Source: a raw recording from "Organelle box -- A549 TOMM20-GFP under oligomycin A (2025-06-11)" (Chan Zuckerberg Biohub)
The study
Live, uninfected A549 human lung adenocarcinoma cells, endogenously GFP-tagged at TOMM20 (mitochondrial outer membrane), get oligomycin A (0.5 or 5 µM), which blocks mitochondrial ATP synthase, or the vehicle DMSO, 3 h or 21 h before the first frame.

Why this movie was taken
It is one field of well 05 (0.5 µM, given 3 h before the first frame), one of nine fields filmed for each of six conditions; it was not chosen for what it shows. Top left: TOMM20-GFP. Top right: brightfield, one plane. Bottom left: nuclear stain. Bottom right: merge, GFP green, nuclei magenta. Andor Dragonfly spinning-disk confocal, 0.349 µm per pixel. Only 3 frames, at 3, 4 and 5 h after treatment, so there is no pre-treatment frame and cells can move, divide or detach unseen between frames. GFP is a maximum projection that may not span the whole cell depth. Fluorescence is reduced in size, with gamma 0.7 and fixed contrast; bright parts can saturate. Bleaching, drift and focus are uncorrected. Fields of one well may overlap and are not independent replicates.

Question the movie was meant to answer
What do the mitochondria, nuclei and overall shape of the cells look like from 3 to 5 h after 0.5 µM oligomycin A, and does anything change?

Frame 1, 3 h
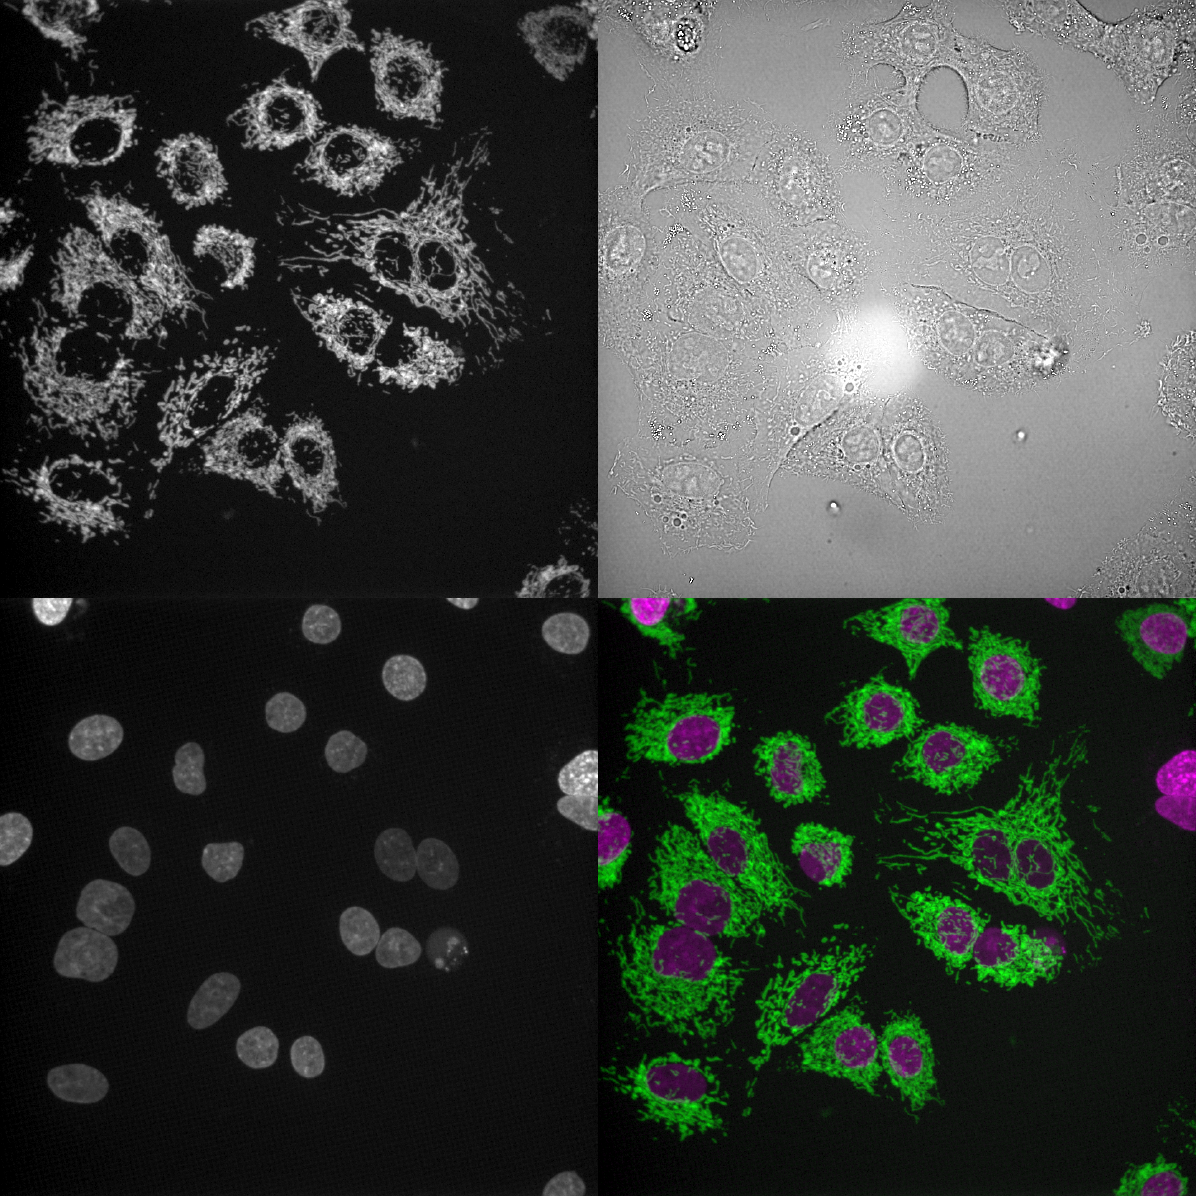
These A549 cells carry mitochondria as branching tubules marked by TOMM20-GFP, an outer-membrane receptor for imported proteins. The signal therefore reports mitochondrial shape and position, not membrane potential or ATP. Normally, respiration pumps protons across the inner membrane, and ATP synthase lets them back in to make ATP, while fusion and fission keep remodelling the tubules. Oligomycin blocks that proton return, which in other cells slows respiration, raises membrane potential and shifts ATP production to glycolysis; energy stress can also activate AMPK and promote fission.

After 3 h, the cells have not suffered general collapse: most remain flat and attached, with smooth oval nuclei and visible nucleoli. Their mitochondria vary, though. A cell with two adjoining nuclei (binucleate, or two close neighbours) sends long tubules to its periphery, whereas many others hold a dense perinuclear mesh, and an elongated cell nearby has shorter, separate rods. Without a pre-treatment frame, none of this can be assigned to the drug, and a DMSO field at the same time shows a similar mix of tubules and meshes. Beside one pair of cells, a nucleus-sized round body, dimly stained but with condensed DNA spots and a refractile, granular look, is probably a dying cell or engulfed remnant. Two bright nuclei at the field's edge lack visible GFP, perhaps because those cells express little tagged TOMM20 or their mitochondria lie outside the projection.

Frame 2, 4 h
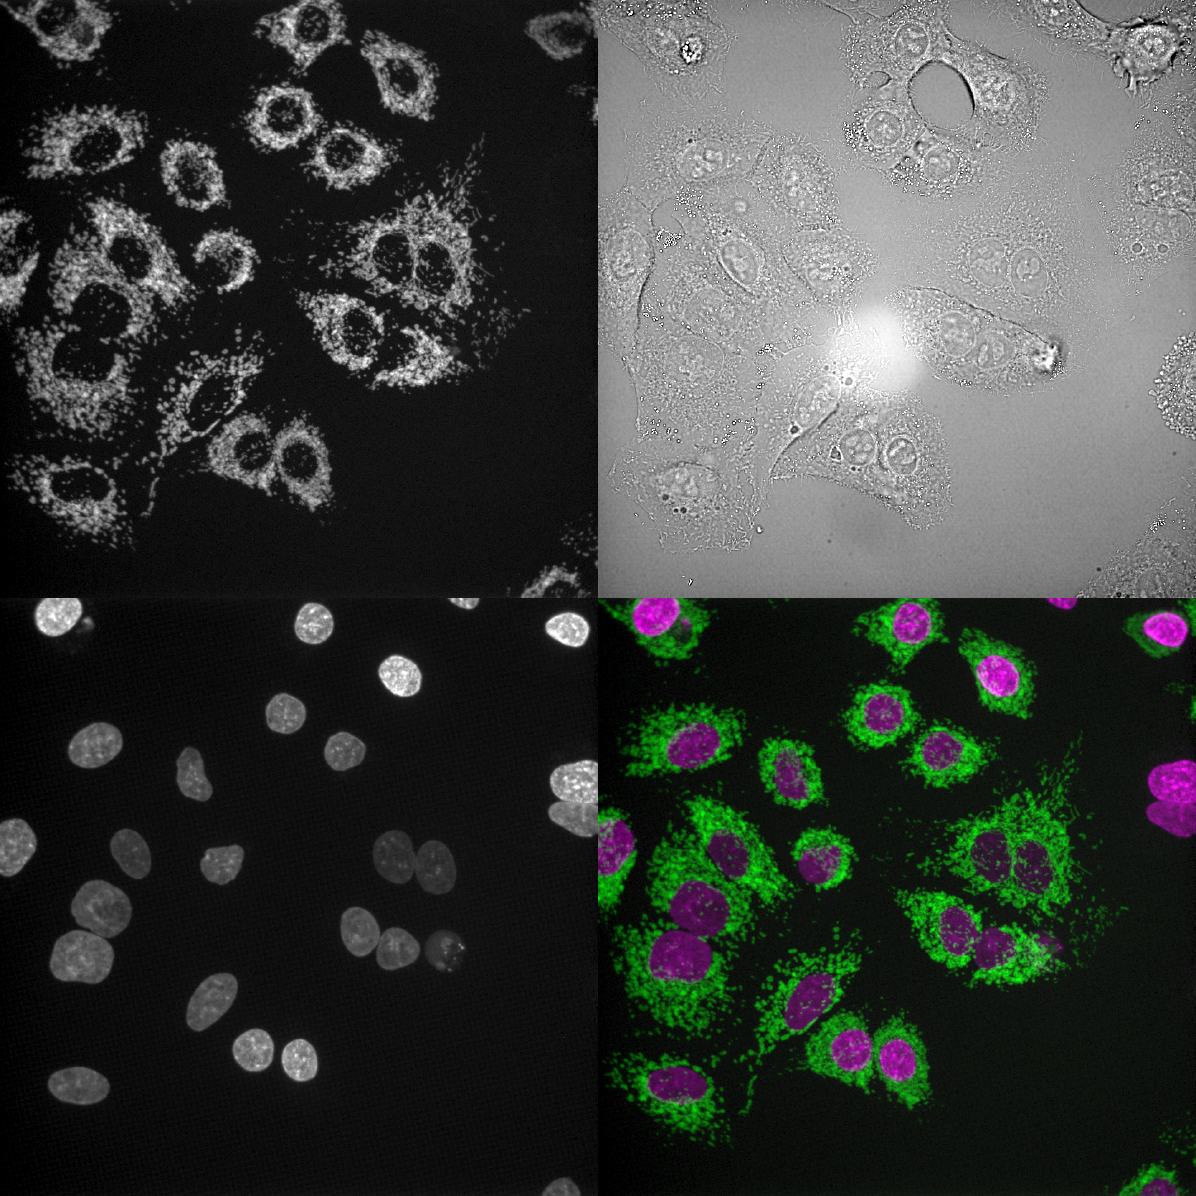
Between 3 and 4 h, most of these cells break up their mitochondrial network: the tubules and meshes give way to short rods and dots. The change is clearest in the cell with two adjoining nuclei, where the long peripheral tubules are now scattered pieces, the longest about a third shorter, though some threads persist. Fission has probably outpaced fusion, perhaps through AMPK promoting DRP1 recruitment, or through OPA1 cleavage blocking fusion. Neither is measured here. Such a field-wide shift suggests a shared stimulus. A matched DMSO field also shortens its tubules over this hour, so oligomycin is not required; light, dye or culture stress is a likely contributor. That field keeps more mesh in some cells, so an added drug effect remains possible.

Most cells stay spread and keep their nucleoli, so this is not general death. One cell near the field's edge has drawn in, with a smaller, brighter nucleus, and another cut off by the edge is already studded with small blebs. In the lower pair and two cells around the cell-free gap, total nuclear stain roughly doubles without nuclear shrinkage, which favours more dye uptake, retention or access to DNA over compaction. Nuclei brighten under DMSO too. The presumed dying body persists.

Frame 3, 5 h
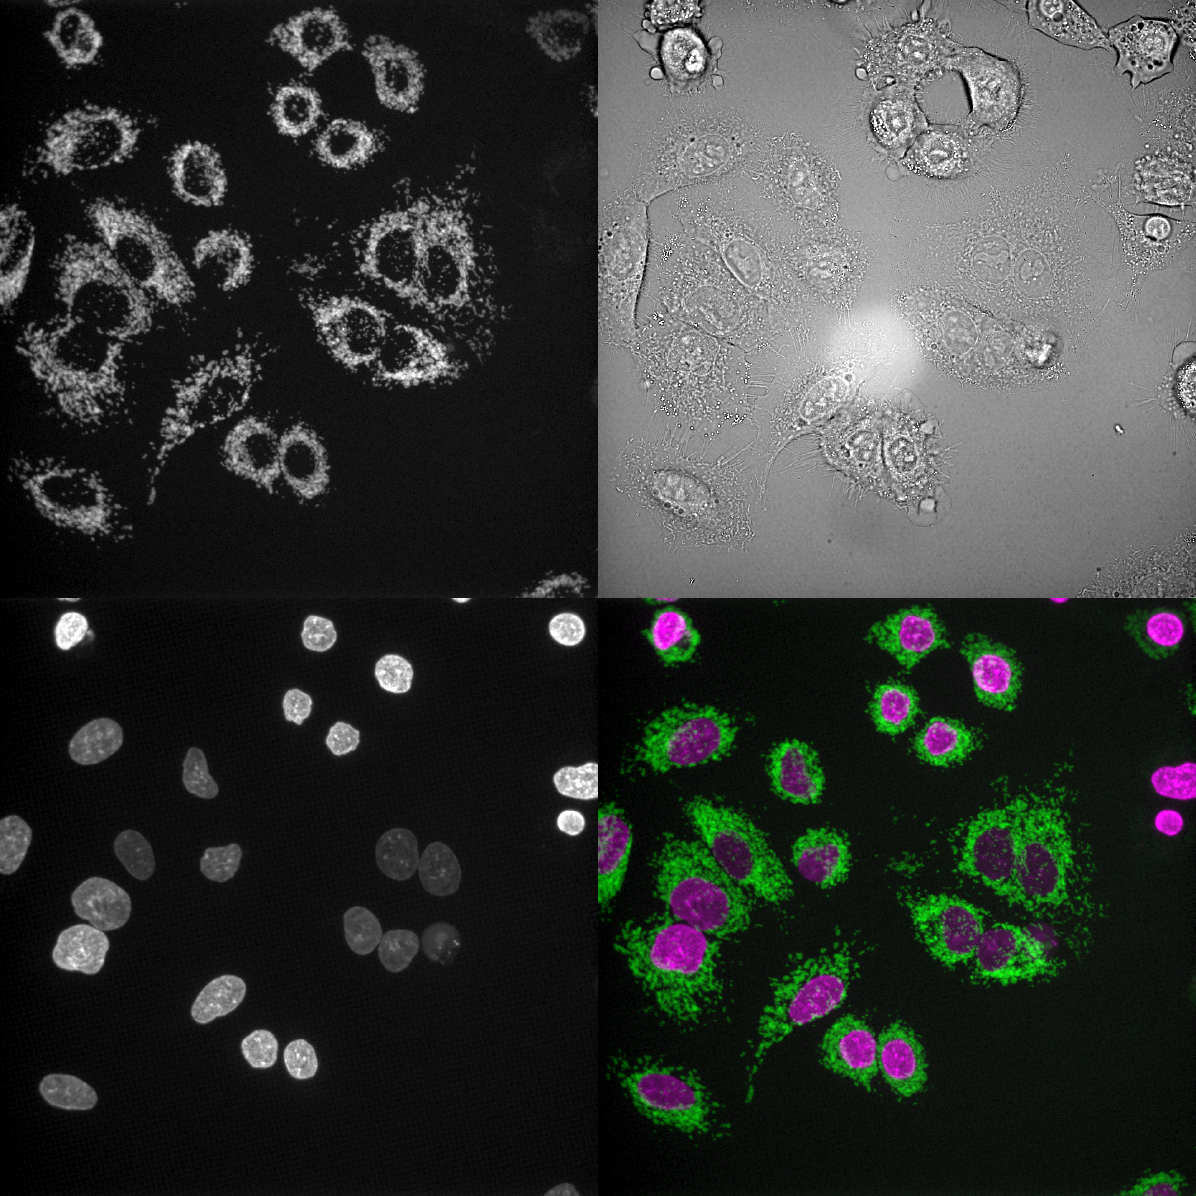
Between 4 and 5 h, part of this population goes from mitochondrial fragmentation to whole-cell contraction. The four cells around the cell-free gap draw in and their nuclei shrink by about 10 to 26%, some outlines becoming uneven. One cell near the field's edge rounds up and blebs, the cell already studded with blebs shrinks to a compact body, and blebs also appear beside the lower pair and the gap cells. Two neighbours without clear GFP pull apart, and one nucleus is now a small, round, refractile disc although its cell stays spread. Thin retraction fibres mark where margins were attached. Probably actomyosin tension is overcoming adhesion, and blebs form where membrane detaches from the cortex.

The gap nuclei that were dim at 4 h gain total stain as they shrink, so compaction and extra dye probably both contribute. Two less contracted cells, the elongated one and a large one, nearly double their nuclear stain with little or modest shrinkage. No nucleus has visibly broken up, so early apoptosis is possible but unproven. Other cells, including the one with two adjoining nuclei, remain flat with dim nuclei although their mitochondria are also fragmented, so fragmentation does not by itself predict contraction. TOMM20 shows no return to long tubules. A matched DMSO field contracts and blebs at least as widely in this hour, so ATP synthase inhibition is not needed; dye-sensitised light damage is a plausible cause.

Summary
A549 mitochondria normally form a network shaped by fusion and fission, while respiration and ATP synthase couple proton flow to ATP production. Oligomycin blocks the synthase. In other cells this raises membrane potential and shifts ATP production toward glycolysis (in mesenchymal stem cells through AMPK [PMC7681096]), and energy stress can favour fission. TOMM20-GFP reports only where the outer membrane is and what shape it takes.

At 3 h most cells were flat, with nucleoli and tubular or meshed mitochondria. By 4 h mitochondria in most cells had become short rods and dots, most clearly where the cell with two adjoining nuclei had held long peripheral tubules. Most cells stayed spread, but several nuclei stained about twice as strongly without shrinking, one cell at the edge had contracted and another was blebbing.

By 5 h mitochondria remained fragmented, and a subset of cells contracted, leaving retraction fibres. Several blebbed, and several nuclei became smaller, brighter and uneven. Other cells stayed flat, so the outer-membrane change was shared while contraction was selective. Fission outpacing fusion, then actomyosin contraction, is the probable but unmeasured sequence. A matched DMSO field went through the same kinds of change, so the sequence does not need oligomycin.

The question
The movie answers the descriptive question clearly but not the causal one, so the overall answer is partly. Mitochondria are tubular or meshed at 3 h and mostly fragmented at 4 and 5 h. Nuclei are mostly smooth at 3 h. Several brighten at 4 h, and at 5 h some are also shrunken and irregular. Cell shape changes latest: most cells are spread at 3 and 4 h, then a subset retracts or rounds at 5 h. These changes cannot be credited to oligomycin: one DMSO field given vehicle 3 h before imaging also shortened its tubules, brightened its nuclei and contracted at least as widely, whereas a DMSO field given vehicle 21 h before changed less. Repeated light, the nuclear dye or culture stress is therefore a likely main cause. Near-UV light harms other cells at low doses [PMC12738901], though the exposure here is not given. Oligomycin could still add to it: mitochondria in one 5 µM field were already in short pieces at 3 h, and some DMSO cells kept more mesh at 4 h. With one field per condition compared and no pre-treatment frame, the size of any drug effect and the frequency of contraction remain open.

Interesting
1. Nuclear staining and contraction go together, but not in a fixed order. The lower pair and two cells beside the gap brightened by 4 h and contracted by 5 h, yet the other two gap cells had barely brightened by 4 h and then contracted strongly, with uneven nuclei. The dim cell with two adjoining nuclei stayed flat. Early doubling without shrinkage favours dye entry or weakened dye efflux, since ABCG2 pumps Hoechst-type dyes out of other cells [PMC5381900]; compaction probably adds to it later. The association is moderately sure, its cause unknown. Test by varying dye and light in DMSO and oligomycin wells, and by measuring integrated nuclear signal and efflux.

2. Edge cells with little or no visible GFP have some of the brightest nuclei. At 5 h two such neighbours have pulled apart, and one holds a small, round, refractile nucleus inside a cell that is still spread, so nuclear condensation can run ahead of cell rounding. They may be a stressed or differently tagged subpopulation. Confidence is low, because few cells are seen and some are cut off. Test with TOMM20 antibody, full-depth stacks and a caspase reporter.

3. The presumed dying body barely changes in 2 h. Its two larger DNA clumps fade, but several fine bright spots persist, and its total stain falls by about a fifth, as in the dim nuclei beside it. Bleaching or focus could explain that, so digestion by a neighbour is not shown. Confidence is moderate that the body is stable, low on what it is. Test with membrane and lysosome markers in frequent z-stacks.

